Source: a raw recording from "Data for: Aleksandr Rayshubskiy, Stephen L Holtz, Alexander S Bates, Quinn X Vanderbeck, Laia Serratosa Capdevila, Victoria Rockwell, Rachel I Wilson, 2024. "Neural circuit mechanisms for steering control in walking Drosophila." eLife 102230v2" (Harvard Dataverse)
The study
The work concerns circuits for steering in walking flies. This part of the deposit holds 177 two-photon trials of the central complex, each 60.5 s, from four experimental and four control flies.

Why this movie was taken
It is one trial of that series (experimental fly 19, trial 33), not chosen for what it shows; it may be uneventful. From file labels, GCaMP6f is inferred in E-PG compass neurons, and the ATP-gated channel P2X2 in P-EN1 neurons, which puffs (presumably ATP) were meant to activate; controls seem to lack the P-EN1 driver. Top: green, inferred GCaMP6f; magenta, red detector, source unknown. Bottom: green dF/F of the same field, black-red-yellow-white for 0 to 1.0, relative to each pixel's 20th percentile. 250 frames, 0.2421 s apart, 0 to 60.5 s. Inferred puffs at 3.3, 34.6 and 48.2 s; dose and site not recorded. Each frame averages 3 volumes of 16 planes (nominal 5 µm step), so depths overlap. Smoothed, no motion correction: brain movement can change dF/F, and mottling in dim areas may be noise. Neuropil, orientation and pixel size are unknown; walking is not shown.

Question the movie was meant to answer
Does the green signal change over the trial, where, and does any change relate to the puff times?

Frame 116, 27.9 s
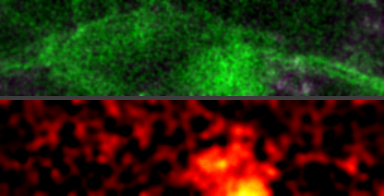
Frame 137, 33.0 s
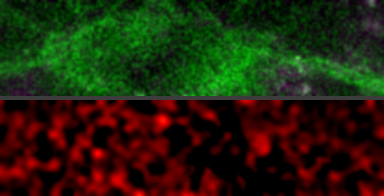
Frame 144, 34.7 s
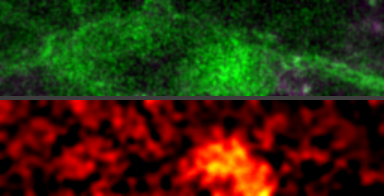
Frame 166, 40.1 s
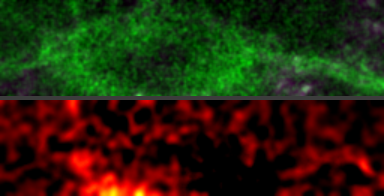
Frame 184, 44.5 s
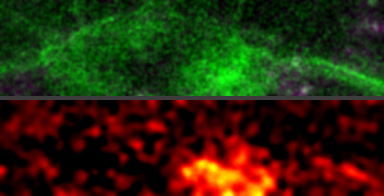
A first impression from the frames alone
A puff pulls an ongoing E-PG bump backward to a fixed starting place, then the bump sweeps forward again. The frames and notes show the lobe core already rising at 34.3-34.7 s. Just after the 34.6 s puff the core weakens while the inner margin leaps to the top of the dF/F scale at 35.0-35.2 s, and activity re-enters the core by about 36.2 s. The same start and order follow the puffs at 3.3 s (lobe silent) and 48.2 s (lobe weakly active). Simple extra excitation should add to the existing peak, not subtract from it and restart elsewhere. In ring-attractor theory a strong local input can reset the bump, and P-EN cells contact offset sectors. Inference: the puff resets compass phase to a fixed sector, then rotates it. The start lies at the cropped field edge, so the true origin may be outside the field.

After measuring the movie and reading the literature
Puffs move the compass bump to one spot
In 15 of 15 puffs in four movies from three flies, compass activity rose at one spot typical of that movie within about a second; the paper's Methods already say that the activity tended to jump to the same place each time, and the backward pull the first reader described is not shown.

Some tests came out against the finding or could not be run. The bump was not shown to be pulled backward at 34.6 s: core signal just after the puff matched that just before (-0.04, p 0.35), and two-frame falls as large occur in 11.9% of frames away from puffs. Loss at the old bump was below 5% of the null in 0 of 15 experimental events. Walking and the whole ring are not available, and only one control could be opened.

What is seen: E-PG compass neurons carry a bump of activity that marks heading. After 3 of 3 puffs in this trial the inner margin of the lobe rose first and its core followed. Only 1 of those 3 moved the measured bump angle by 45 degrees or more. The sweep that followed is not special: the core also trails the inner edge by about 1 s away from puffs, and a no-puff trial shows a similar, broader lag and an even larger inner-over-core excess.

The wider idea, a fixed landing place, holds better. Across four experimental movies from three flies, activity rose at the site predicted by the other puffs in 15 of 15 events, and landed within 30 degrees in 13 of 15. That alone does not prove a reset, because flies 17 and 22 began from nearly one phase each. Among 8 events with a real jump, 6 landed within 30 degrees. The one movie with scattered starts, fly 19 trial 16, had 2 of 4 at first and 4 of 4 half a second later, with unequal shifts.

The control limits the claim. In fly 04 the shared site also gained signal in 6 of 10 events, and maps agreed weakly (r 0.21, p 0.0007). That site is its usual active lobe, but my data do not show that P-EN1 drive is required. The paper's control comparison says so.

Could processing produce it? Each frame averages three volumes and all depths, so a fast slide and a jump look alike, nearby sectors can overlap, and the cropped edge can make an outside event look like a start at the margin. Smoothing and the 20th-percentile baseline alter size and extent, but would not time-lock a rise to puffs. Puffs were hand-timed by the authors, so starts are not random.

The nearest paper opened is the source itself. Its Methods say that the bump tended to jump to the same location in every trial, and Figure 4 concerns these jumps. A fixed local P-EN1 input is the likely cause, by inference. Little is new, so I score it low.

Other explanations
1. Constant added shift: about 8%. Against: shifts of differing sign in trial 16. For: fly 17 had near-equal starts and shifts (-108, -111, -92), and fly 22 hardly moved (0 of 5 jumps of 45 degrees), so neither separates the two. 
2. Excitation added at a fixed site, with no active pulling back: about 75% as the account of the 34.6 s event. For: core unchanged (p 0.35), inner edge up; no off-site loss above null in 15 events. I withdraw my earlier point that fading maps showed competition; blue areas in a check did not pass the test in a check. 
3. Spontaneous movement: under 3% for the onset in the main movie, though random-time shifts of 45 degrees or more are common (13 to 40% in experimental movies); about 60% for the later sweep. 
4. Puff effect not needing P-EN1 P2X2 (ATP, pressure, arousal or a turn): about 10%. For: control gain at the shared site in 6 of 10 events, landing within 30 degrees in 6 of 10, jumps of 45 degrees or more in 4 of 10 (against 29% at random times); mean map r 0.21, p 0.0007. Against: control total change not above null (p 0.36), the same lobe is its usual active site, its null is small (278 times), and the paper reports that jumps rarely follow ATP in controls. 
5. Brain motion: under 3% for 34.6 s; up to about 0.75 px after 48.2 s.

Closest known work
Nearest opened: PMC12279373: same data, same jump, same-location statement; what is left as new is only the phase-before/after count and the path after landing, neither strong. PMC5440168 (opened by keyword): P-EN activation with E-PG imaging for connectivity; no local puff reset in passages read. PMC10881393 (opened by keyword): focal stimulation of FC2, not P-EN. PMC5529380, PMC8425968: search openings only, models or behaviour. The Green et al. 2019 paper, cited for the procedure, and Green et al. 2017 were not in the open collection under the ids I tried; my memory that they show P-EN puffs repositioning the E-PG bump is a lead only.

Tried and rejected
Core loss at 34.6 s: tested, not shown. Suppression of the old bump across events: tested, 0 of 15 below 5%. Puff-specific sweep: not shown. Motion or saturation as the cause of the main event: rejected. Could not be run: whole-ring phase (lower sectors lie outside the field), alignment with walking, a phase test with randomly timed puffs, and a second control (the movie limit was used).

